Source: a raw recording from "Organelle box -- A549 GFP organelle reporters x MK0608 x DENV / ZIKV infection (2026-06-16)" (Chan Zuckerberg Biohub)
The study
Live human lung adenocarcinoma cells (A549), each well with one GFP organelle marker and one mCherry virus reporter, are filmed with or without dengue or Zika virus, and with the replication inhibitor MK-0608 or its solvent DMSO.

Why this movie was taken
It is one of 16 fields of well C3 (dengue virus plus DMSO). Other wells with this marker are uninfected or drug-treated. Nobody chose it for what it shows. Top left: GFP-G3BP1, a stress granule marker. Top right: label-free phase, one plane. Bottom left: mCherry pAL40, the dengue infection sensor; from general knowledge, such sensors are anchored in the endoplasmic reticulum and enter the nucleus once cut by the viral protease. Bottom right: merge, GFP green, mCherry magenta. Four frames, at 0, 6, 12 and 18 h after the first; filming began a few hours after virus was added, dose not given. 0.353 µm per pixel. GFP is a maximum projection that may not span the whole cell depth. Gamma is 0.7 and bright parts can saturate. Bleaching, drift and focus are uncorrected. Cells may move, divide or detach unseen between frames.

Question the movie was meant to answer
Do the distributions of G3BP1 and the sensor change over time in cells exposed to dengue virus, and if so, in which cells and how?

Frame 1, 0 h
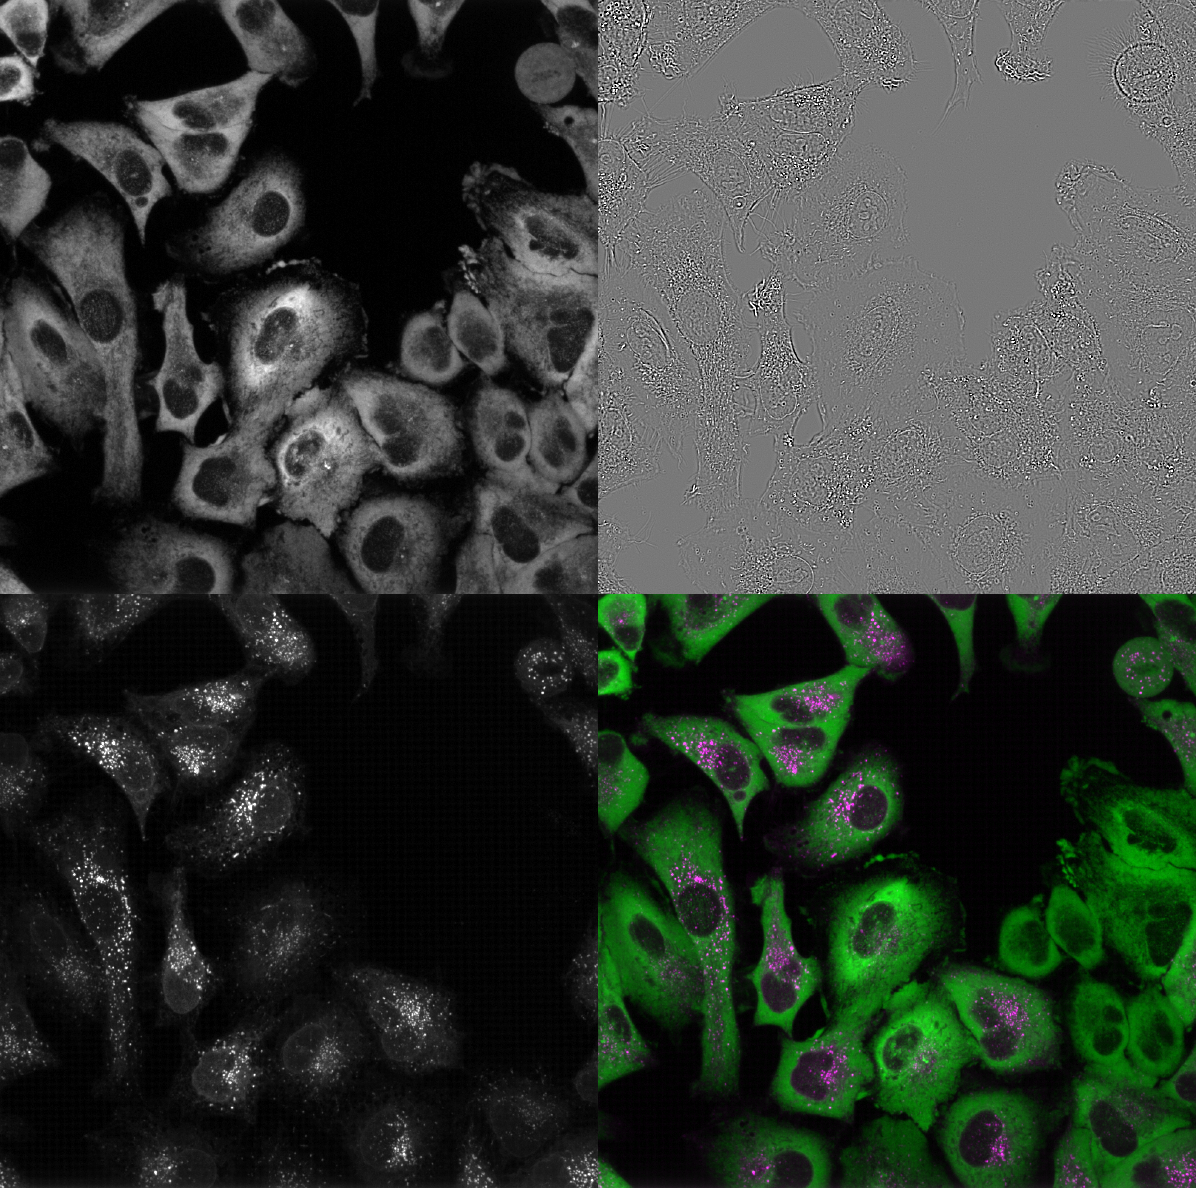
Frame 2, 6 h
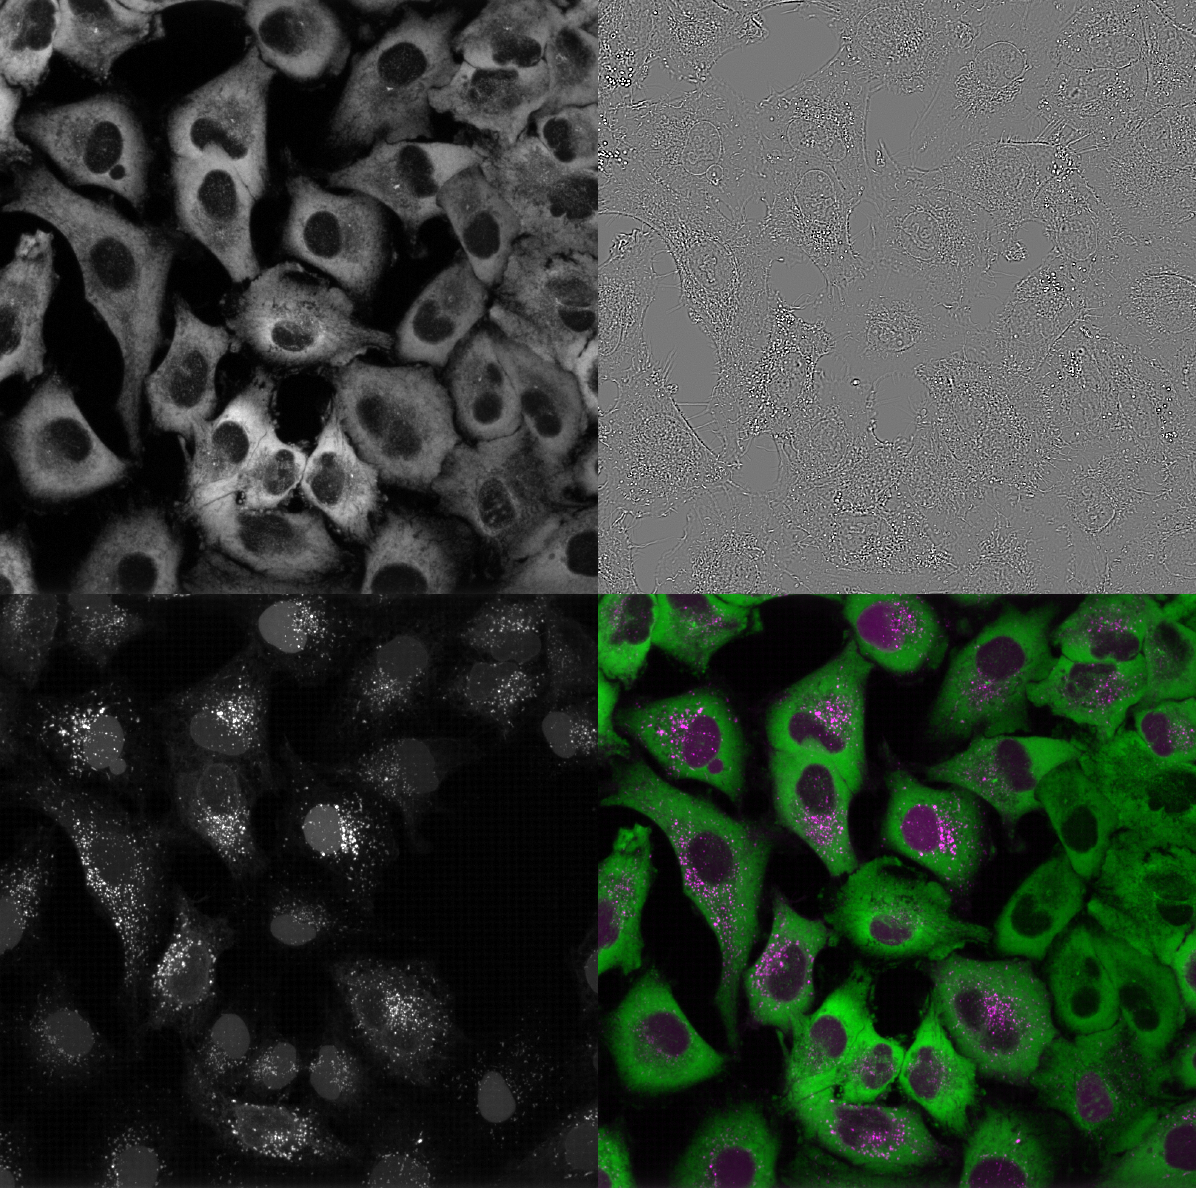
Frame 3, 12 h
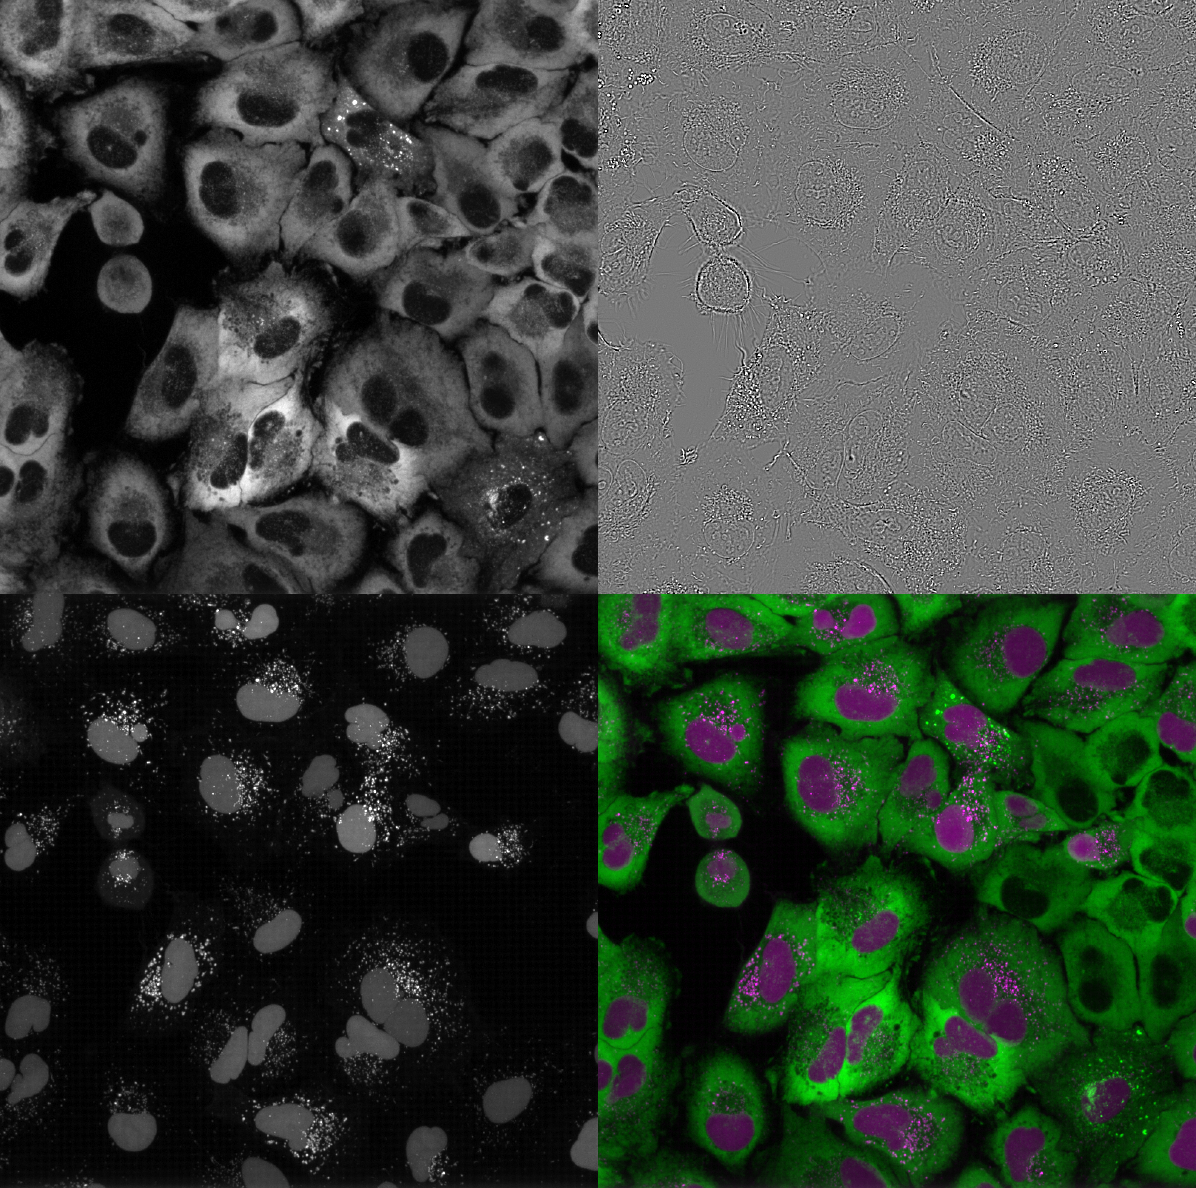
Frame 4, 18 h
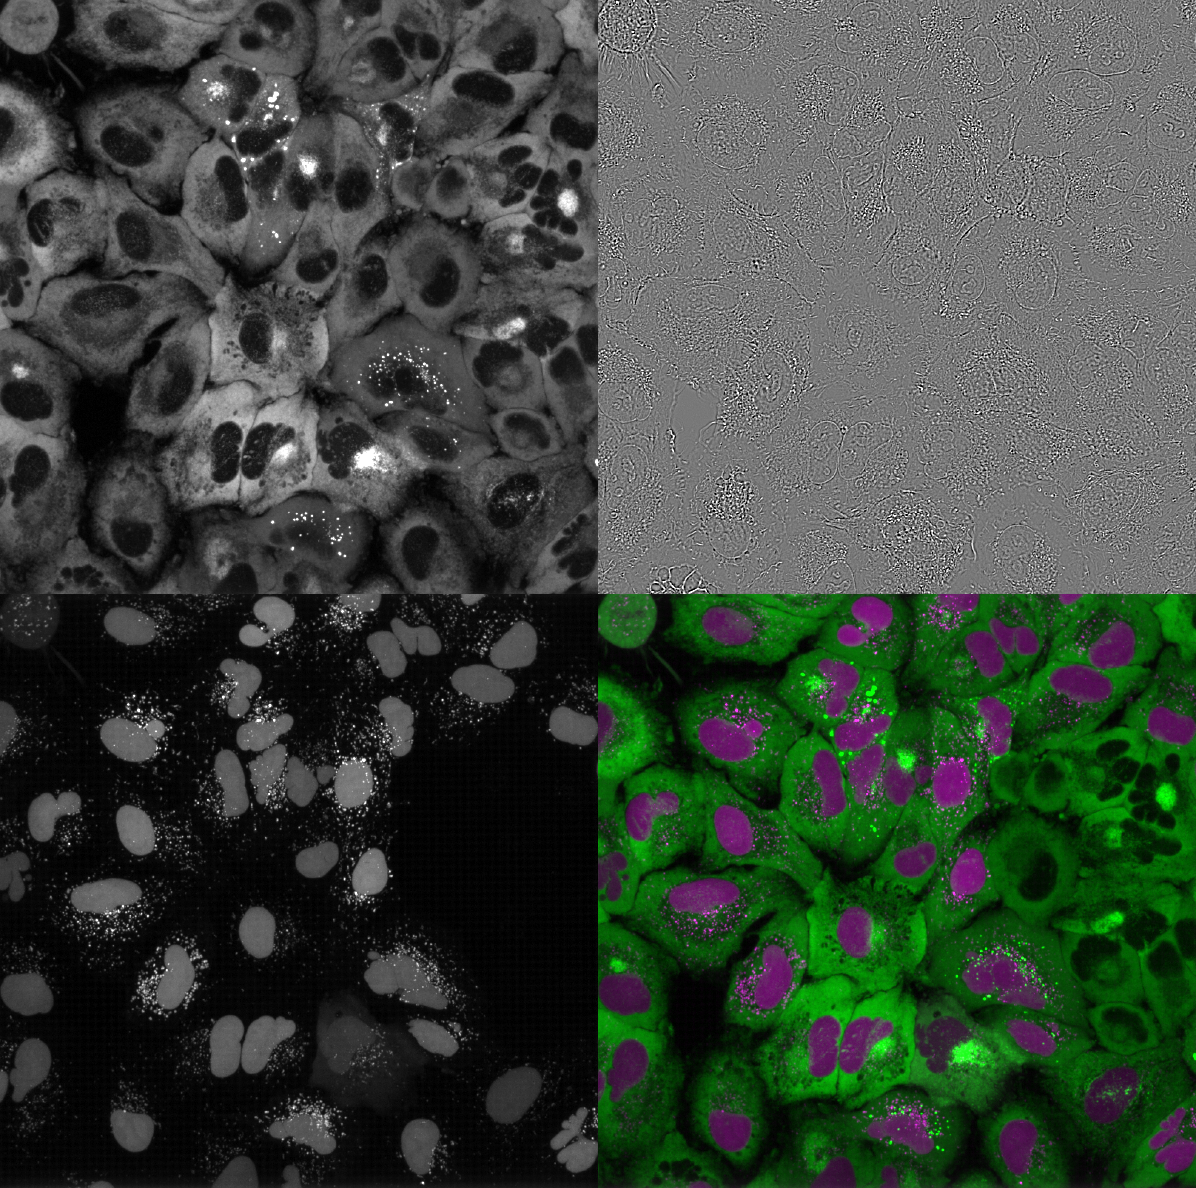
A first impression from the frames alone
A clump-bearing cell loses nuclear mCherry retention while G3BP1 stays excluded. The nucleus was filled at 12 h; at 18 h mCherry spreads through the cytoplasm and the nucleus is dimmer than its neighbours. My earlier reading was that nuclear level about halved while total changed little, so existing mCherry moved out. Neighbours keep sharp nuclear signal and cleared cytoplasm. Failed import or retention fits, and dengue protease can degrade nucleoporins (PMC7354628); G3BP1 can also sequester transport factors in condensates in other settings, so the clump itself might impair transport. Early mitotic envelope breakdown or a small-molecule leak remains possible.

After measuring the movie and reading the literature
One infected cell's nucleus lets go of mCherry
In one dengue-exposed cell, the red protein that had filled the nucleus six hours earlier appears to have spread through the cell body, while the stress-granule protein G3BP1 still stays largely out of the nucleus.

The tests that would settle the cause (DNA stain, inert size markers, minute-scale filming) cannot be run on this archive. The result is one cell in two frames.

The sensor is thought to sit on the endoplasmic reticulum until the dengue protease cuts it, after which mCherry enters the nucleus. At 12 h this cell had a lobed, mCherry-filled nucleus and nearly dark cytoplasm. At 18 h mCherry was smooth to the cell edge, the nucleus was half as bright and a large G3BP1 clump lay beside it. Nuclear level fell from about 195 to 100 and puncta-poor cytoplasm rose from 6-11 to 28-45. The paired neighbours brightened and stayed sharp. Total signal rose from 341k to 438k, so loss by destruction is unlikely, but exit from the nucleus and newly cut sensor that failed to enter cannot be separated. Nuclear GFP stayed low (61 at both times), though GFP nucleus/cytoplasm rose from 0.18 to 0.27 because cytoplasm dimmed. Display gamma and projection affect the sizes of these numbers, not the contrast with neighbours; identity across six hours is inferred.

In four infected fields at 18 h, 209 of 242 segmented objects had N/C of 8 or more. I inspected all 22 below 6: the target is the only spread, single cell that had visibly lost a filled nucleus. The fields share a well and may overlap. Uninfected cells cannot serve as a control, since their sensor is uncut.

The clump idea is weak: 5 of 6 clump-bearing reporter cells retain nuclear mCherry, including the adjacent cell, and arsenite work separates granules from import failure. Virus-made pore damage is plausible from published nucleoporin loss, but other converted cells do not show the change.

Interphase rupture is the nearest precedent: mCherry-NLS leaks and recovers within about an hour, and blebs rupture repeatedly. Yet the lobed shape is no special support, since 52 of 112 nuclear regions are equally indented, and G3BP1 did not flood in. Division remains possible: a likely newly divided pair without clumps has similar mCherry ratios, and one daughter has the same GFP ratio, 0.27. The target's size, lobed nucleus and missing partner argue against it.

I put rupture or barrier loss at 35%, failed import or early stress 28%, mitosis 18%, nucleoporin damage 10%, clump effect 4%. The record does not report this. What remains is a rare reversal of a protease sensor, a new instance of known loss of nuclear retention, with cause untested.

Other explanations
1) Failed active import with intact size barrier (stress, energy/Ran loss, early death), about 28%. For: small cargo moves, nuclear G3BP1 stays low; large clump. Against: cell is spread; no later frame.
2) Mitotic entry or exit, about 18%. For: rounded cells have diffuse mCherry; a likely newly divided pair in other2 at 18 h has background-subtracted mCherry N/C about 5.8 and 3.8 and GFP N/C 0.58 and 0.27. The lower GFP value equals the target's whole-mask 0.27, so GFP exclusion does NOT rule out recent division. Against: target is single, spread and large, with a lobed nucleus as at 12 h and no diffuse partner.
3) Dengue-protease nucleoporin damage, about 10%. For: infected; nucleoporin loss published (PMC7354628). Against: 209 of 242 objects have N/C >=8 and only this one visibly reversed.
4) G3BP1 clump impairs transport, about 4%. Of 6 visually judged clump-bearing reporter cells, 5 sit beside filled nuclei: main (453,282), main (165,307), other2 (333,365), other3 (263,286), other4 (491,134); only the target does not. Three more clumps lie in mCherry-negative cells and cannot be scored. Thus not sufficient; 1 of 6 cannot test a contributory role.
5) Tracking error, overlap or other, about 5%.

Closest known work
Nearest: PMC4962089 (opened, passages): mCherry-NLS drops from the nucleus in interphase ruptures and recovers; same readout, but lamin A/C-deficient cells, no virus. Left as new: only one instance in a dengue-exposed cell with a protease sensor and a G3BP1 clump.
PMC13761373 (opened, passages): nuclear blebs rupture repeatedly in NLS-GFP cells; no virus.
PMC7354628 (opened, passages): dengue/Zika alter nucleoporins in Huh-7; no live retention reporter in passages read.
PMC9640912 (opened, passages): ER-anchored dengue sensor becomes nuclear from about 8 h; no reversal in passages read.
PMC12336820 (opened, passages): cleavage kinetics of such sensors; no reversal in passages read.
PMC9138870 (opened, passages): stress impairs import independently of stress granules; HeLa, no virus.
PMC7051184: search hit, not opened.

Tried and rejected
N/C thresholding flags mostly uncut-sensor or mitotic cells, so all 22 objects below 6 at 18 h were inspected. Earlier 12 h candidates were viewed and explained by ER signal or rounding. A smooth-cytoplasm detector nominated the target but also dim nuclei and ER. The automatic clump detector flags mainly bright cytoplasm, so clump counts are by eye and small. Nuclear lobing was tested as a rupture predictor and failed to discriminate. GFP exclusion was tested against the newly divided pair and separates it only partly. Phase gave no usable chromatin information.

